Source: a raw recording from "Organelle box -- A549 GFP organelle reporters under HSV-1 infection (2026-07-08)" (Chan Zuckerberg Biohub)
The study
Live A549 human lung adenocarcinoma cells, each well carrying one GFP-tagged organelle marker, are left uninfected or infected with mCherry-tagged herpes simplex virus 1 and imaged on a spinning-disk confocal. For this marker there are 32 infected fields (wells B2, C2) and 18 uninfected control fields (A2, D2).

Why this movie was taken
It is one field of a systematic collection pairing organelle reporters with label-free imaging, not chosen for what it shows. Virus was added at MOI 3. Top left: GFP-TOMM20 (mitochondrial outer membrane), a maximum projection that may not span the full cell depth. Top right: label-free phase reconstructed from brightfield, one plane. Bottom left: viral mCherry, which fills infected cells, one plane. Bottom right: Hoechst (DNA), one plane. Seven frames, at 0, 3, 6, 9, 12, 15 and 18 h after virus addition; 0.351 µm per pixel. Fluorescence is shown at gamma 0.7 with fixed contrast, and the brightest parts can saturate. Bleaching, drift and focus are uncorrected. Cells can move, divide or detach unseen between frames. Fields of one well may overlap and are not independent replicates.

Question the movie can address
What, if anything, happens to mitochondria, nuclei, cell shape and viral mCherry over 18 h after virus addition, and how does this compare with uninfected fields?

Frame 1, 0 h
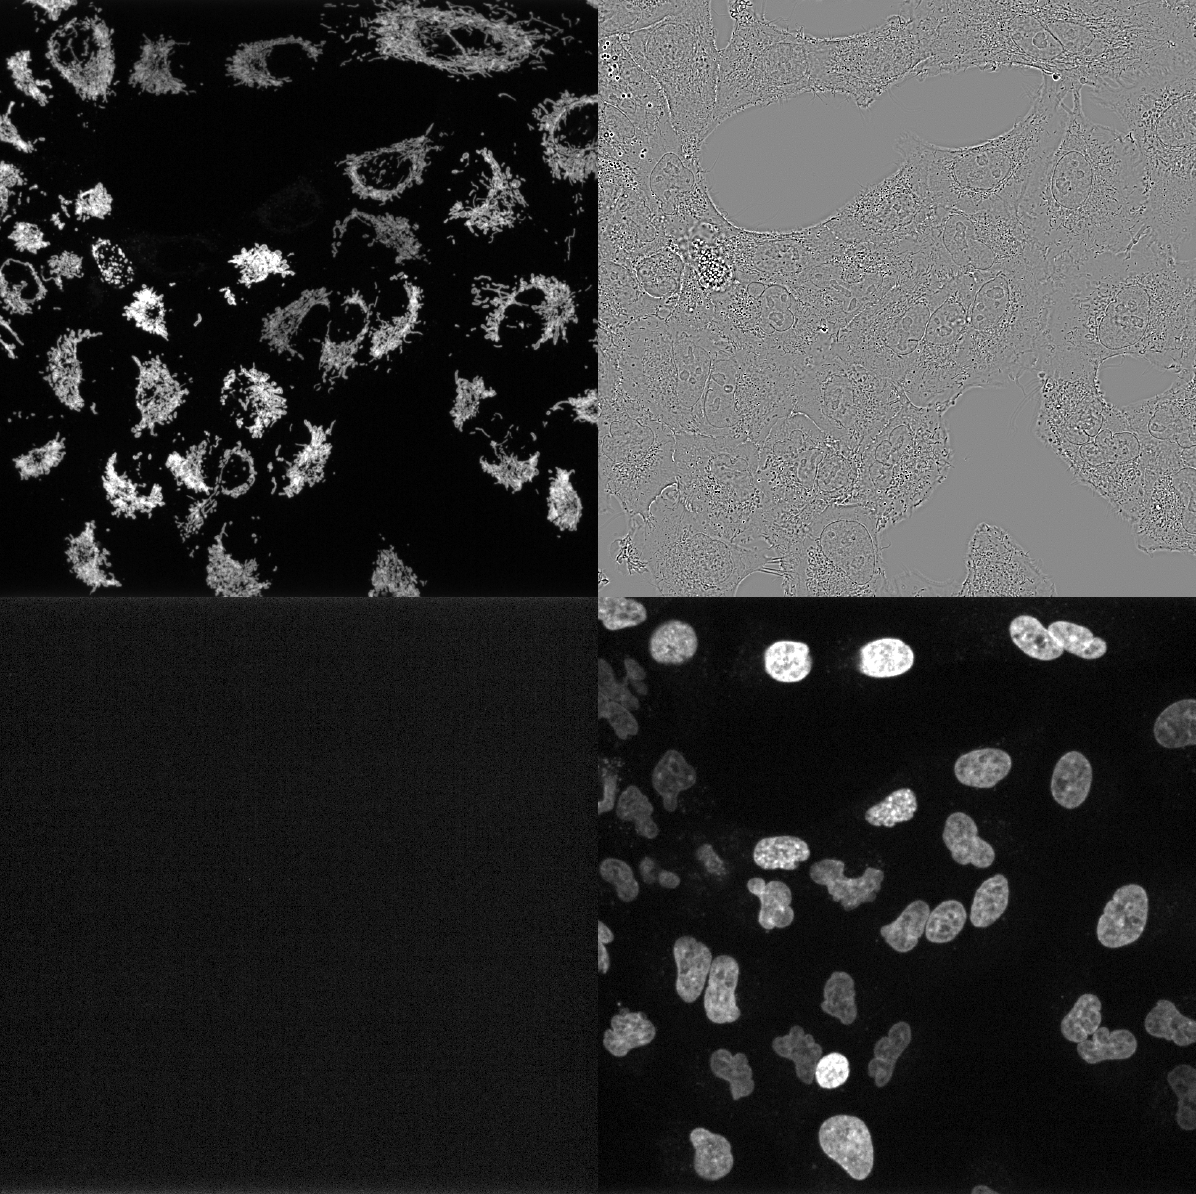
These A549 lung carcinoma cells form an adherent, incomplete epithelial sheet, with flat cells spread around cell-free gaps. GFP-TOMM20, part of the outer-membrane import complex, reports where mitochondria lie and how they are shaped, but not whether they respire. HSV-1 is known to deliver its DNA to the nucleus, where viral genes are expressed in a cascade and genomes replicate in compartments that displace host chromatin. The experiment asks how mitochondria, nuclei and cell shape change as that programme runs.

The cells now look like a pre-expression baseline: no viral mCherry rises above background, which is expected before new viral protein is made and does not show whether particles have entered. Most mitochondria form dense threads and networks beside or around the nucleus, often as one-sided crescents, and reach farther out in the largest spread cell at the top. Two cells with bright nuclei carry barely detectable GFP, probably through low reporter expression. Many nuclei are already lobed, so that shape cannot later be credited to infection. One granular, refractile cell at left has punctate mitochondria and a faint, small nucleus; it is probably stressed or dying already, too early to blame viral replication.

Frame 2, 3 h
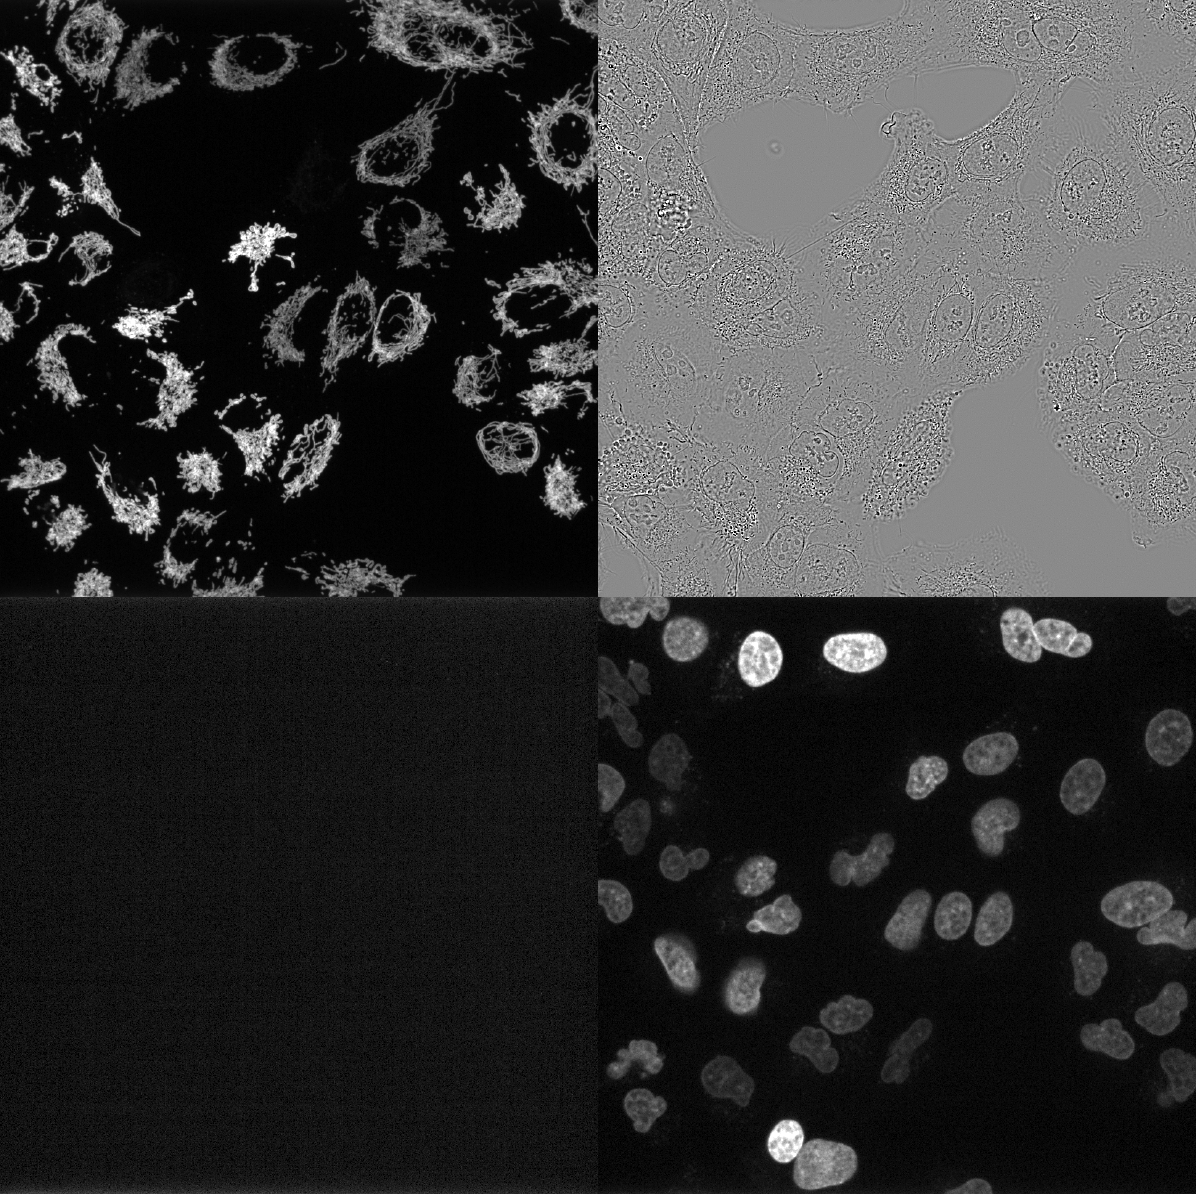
The cells remain in a phase before detectable viral expression, but their mitochondria are already changing while the sheet goes on moving. No mCherry rises above background, so entry and early viral transcription could be under way unseen. Nuclei keep speckled chromatin and visible nucleoli, without obvious large chromatin-poor compartments. Hoechst is dimmer in many cells, which bleaching or focus could explain.

The cells are motile: one of the low-GFP cells has moved its nucleus toward the upper gap and pushed a ruffled edge into it, probably by actin-driven protrusion.

Mitochondria become longer and better connected: free ends per 100 µm of thread fall from 38 to 33. In the central trio, the rightmost cell's one-sided crescent has become a ring around its nucleus, and another cell has formed a cage of long filaments. Cell spreading or transport along microtubules could contribute, but two other infected fields show the same fall and three uninfected fields stay at 37–39, so an early response to virus is likely, although a well effect is not excluded. HSV-1 is known to elongate mitochondria in other cells, from 4 h after infection [PMC11045090]. General fragmentation is not evident.

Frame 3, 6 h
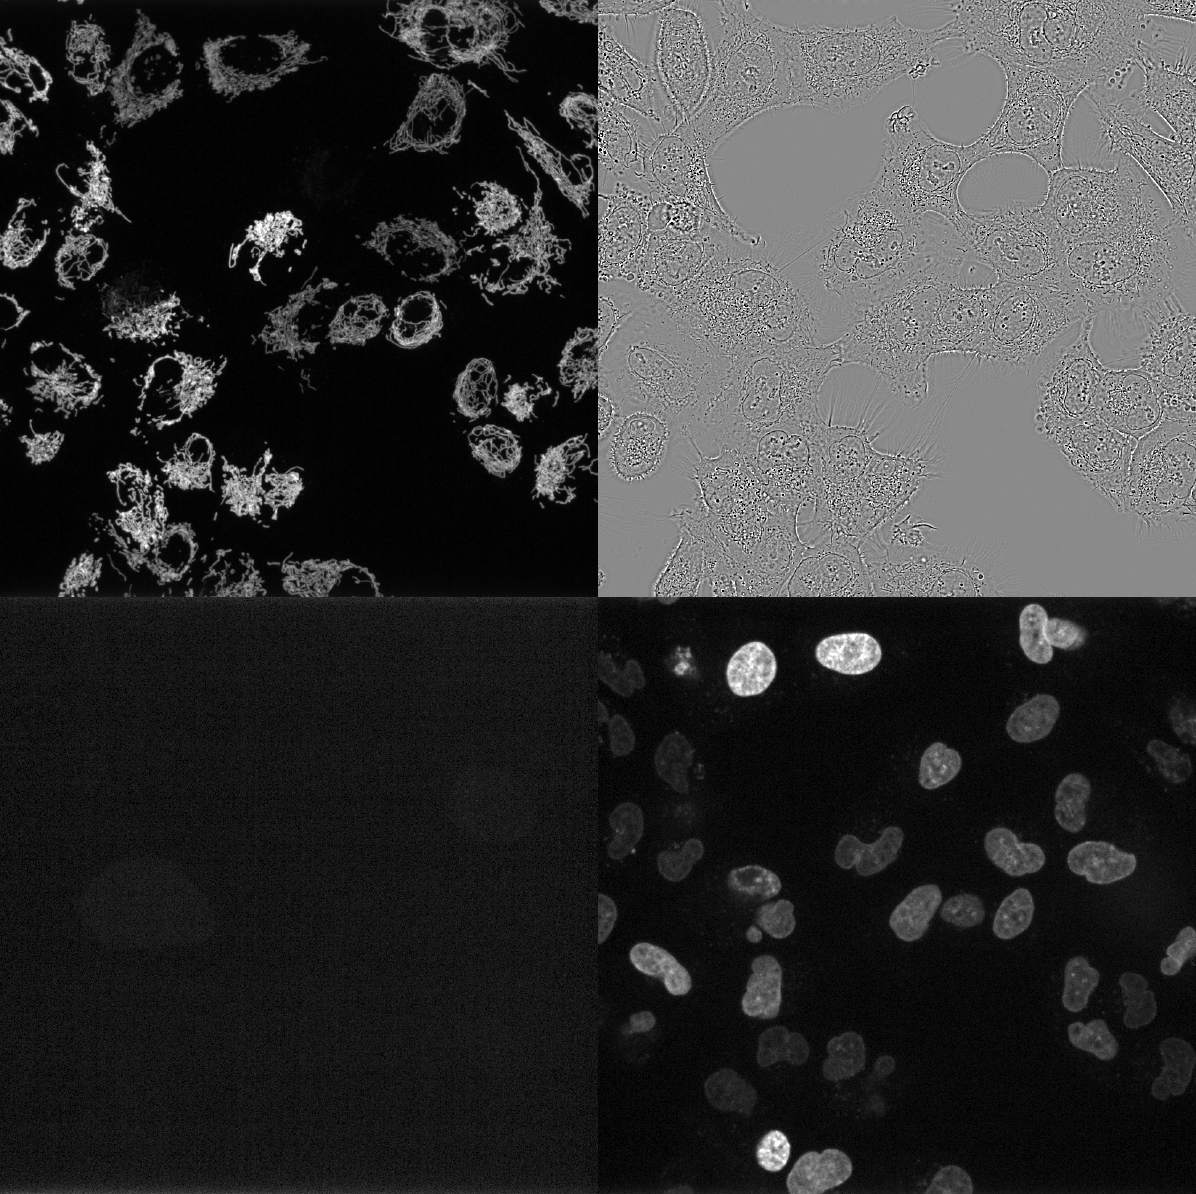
Viral gene expression has now become detectable in the first cells. mCherry rises just above background left of centre, evenly over both the low-GFP cell's nucleus and its brighter neighbour's, and more faintly in a spread cell right of centre, over one nucleus. The left pair were separate dim and bright cells at 3 h, so one shared viral signal suggests that their cytoplasms may already be continuous. The low-GFP cell's nucleus has changed from evenly speckled to a dim interior with bright clumps near its edge. This would fit early viral replication compartments pushing chromatin aside, but a focus shift could mimic it. Onset is staggered, probably because genome dose and host state differ between cells.

Mitochondria have lengthened further across the field. In the left pair, the bright compact mass has loosened into shorter filaments, but the dim and bright networks still occupy separate halves of the shared area.

The sheet is losing ground: cells bridge the upper gap and split it, while cells bordering the lower gap pull back on fine retraction fibres, and cell-free area rises from 18% to about 24%. This reaches well beyond mCherry-positive cells, yet gaps narrowed over the same interval in three uninfected fields, so ordinary motility is an unlikely full explanation. One upper-left nucleus has become a small chromatin cluster, through either mitosis or death.

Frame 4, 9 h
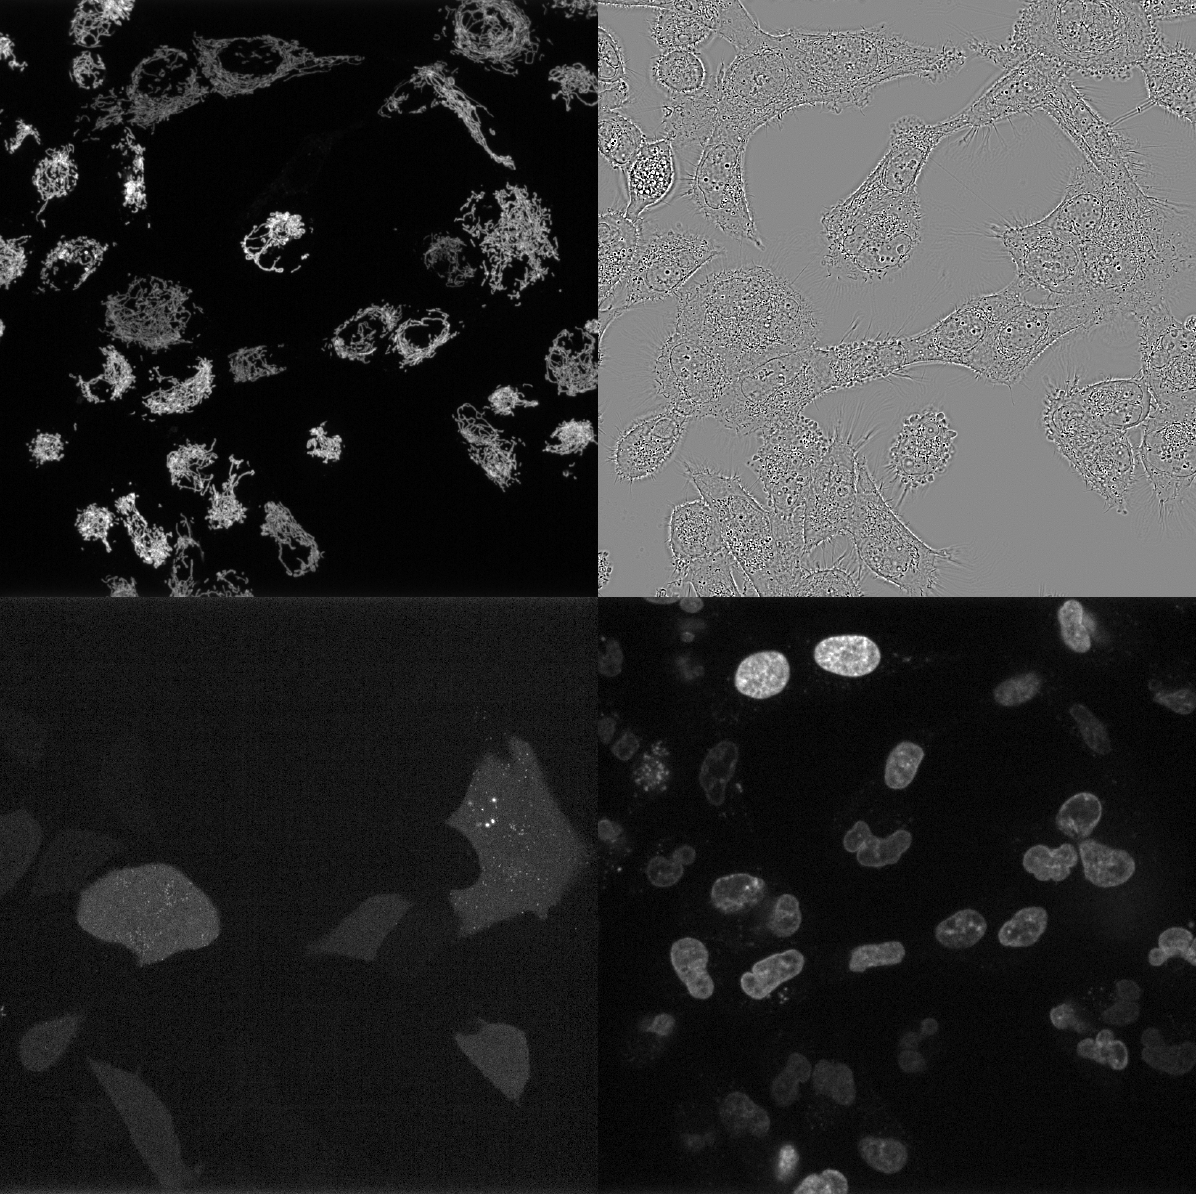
Viral gene expression has accelerated and spread: mCherry has risen strongly in the two cell areas that showed it first and is now clear in at least four others, with fainter areas at left. This staggered onset probably reflects differences in genome dose and host state; onset varied by more than 3 h between cells in another HSV-1 study [PMC5671993]. Bright mCherry bodies lie over the upper nucleus of the right area, possibly viral assemblies.

Cell fusion now looks likely. The left area still shares an even signal across two nuclei, and its dim and bright mitochondrial halves have given way to one network of intermediate brightness, as mixing after fusion would produce. At right, mCherry covered one nucleus at 6 h and now sits at the same level over two, with mitochondria that look continuous. Overlap cannot be excluded without a membrane marker. The left area's clumped nucleus keeps its dim interior and brighter edge, which favours chromatin displacement over a passing focus shift.

Mitochondria remain long threads in most mCherry-positive cells, some spread and others compact, without general fragmentation. The sheet keeps retracting, and about a third of the field is now cell-free. An isolated cell in the lower gap has contracted without detectable mCherry. Two adjoining rounded cells now occupy the place of the upper-left cell with clustered chromatin, which fits division.

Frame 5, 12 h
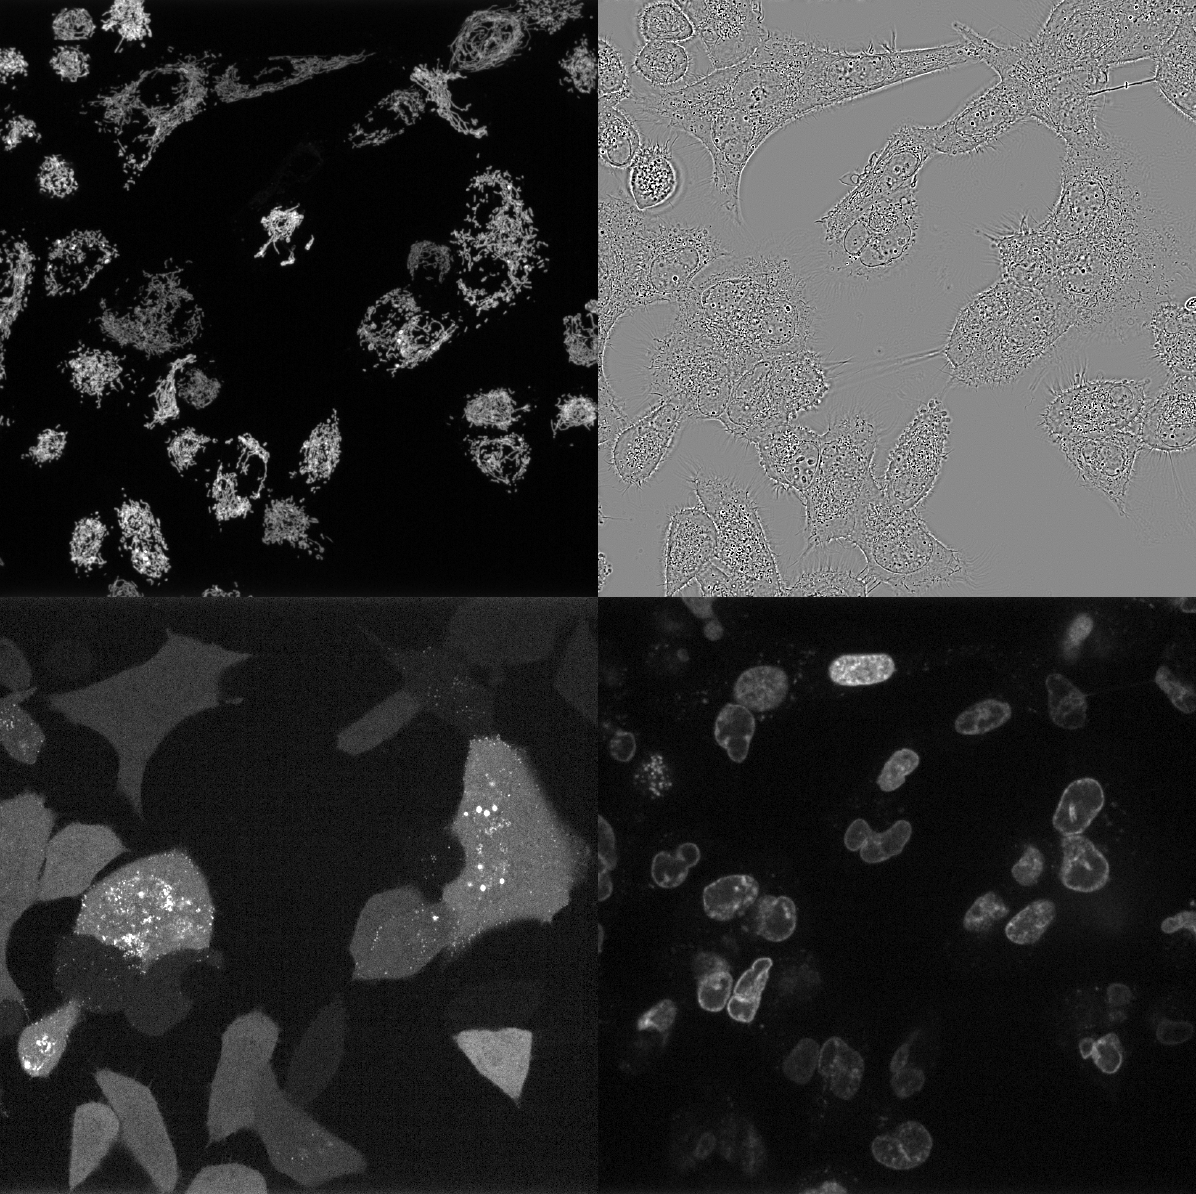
The infection has passed from scattered onset to field-wide viral expression: most cells now carry mCherry, at very different levels. In the early left area, puncta crowd over and beside the nuclei. In the right area, large round bodies now lie within the outlines of both nuclei, while small puncta line the cell edge. The nuclear bodies could be viral protein at assembly sites and the small puncta virus in transport, though mCherry-filled vesicles are possible. Dim neighbours carry puncta near these borders, perhaps from cell-to-cell transfer.

Nuclei in several mCherry-positive cells now have dim interiors and bright rims, strengthening the chromatin-displacement reading. The bright upper nucleus whose cell lacks clear mCherry stays speckled.

Another fusion is possible: a star-shaped upper-left area carries nearly equal mCherry over two nuclei that have moved together, where only one was faintly positive at 9 h. The central pair have reached similar mCherry levels but keep distinct, abutting mitochondrial networks with a short row of puncta between them, so they are probably still separate. The central pair have also lost their leftward bridge, leaving retraction fibres.

Mitochondria begin to shorten: free ends rise from 32 to 37 per 100 µm of thread, and mitochondria ring the nuclei at right, but threads persist. The contracted lower-gap cell has respread with faint mCherry, so its contraction was reversible.

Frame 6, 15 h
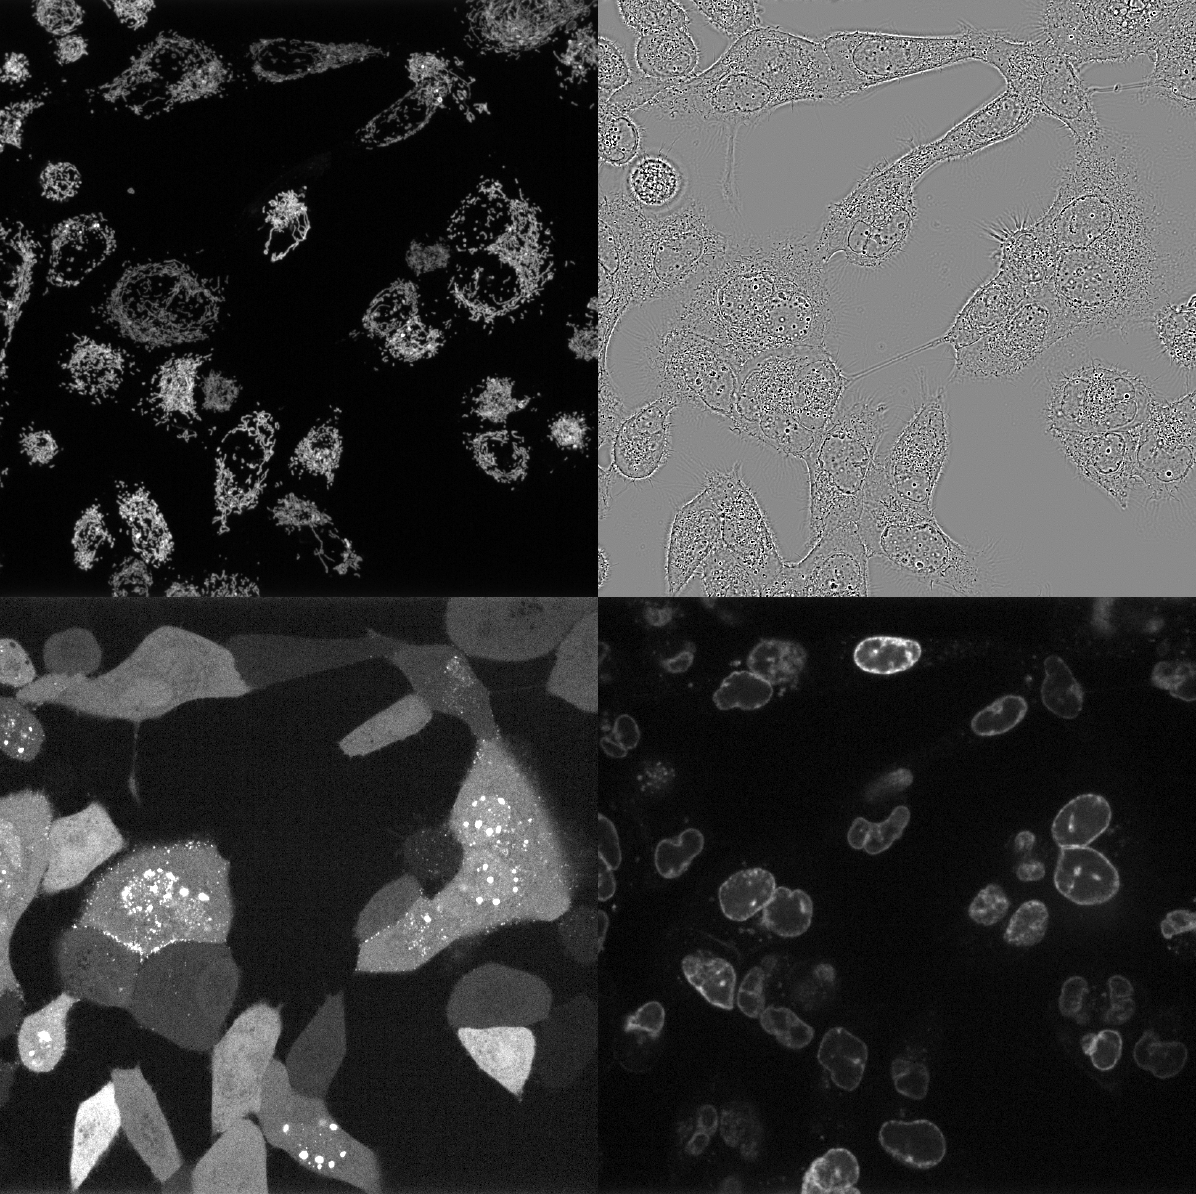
Viral expression keeps rising and is now visibly organised inside cells. Large round mCherry bodies multiply in the right area, nearly all within the outlines of its two big nuclei, which are themselves swelling; similar bodies have newly appeared over the nucleus of the cell just below the respread lower-gap cell. They are probably intranuclear accumulations of viral protein, perhaps at assembly sites. Smaller puncta now line the left area's border with dimmer neighbours. HSV-1 virions are known to be delivered to cell junctions during cell-to-cell spread [PMC8704881], but puncta alone do not show virions.

The elongated upper cell offers the clearest timing: as its mCherry first becomes distinct, its speckled chromatin moves to the rim and into clumps. This supports linking chromatin displacement to viral progression.

A sharp mCherry step, edged with puncta, now divides the central pair. The brighter cell's signal has more than doubled since 12 h and runs on into the right syncytium-like area, so it has probably joined that area, while its partner stays separate.

Mitochondria cage several nuclei as short threads without general collapse. Most cells remain attached and spread, but about a third of the field stays cell-free, against 6% or less in three uninfected fields. The pair in the upper gap still lacks clear mCherry.

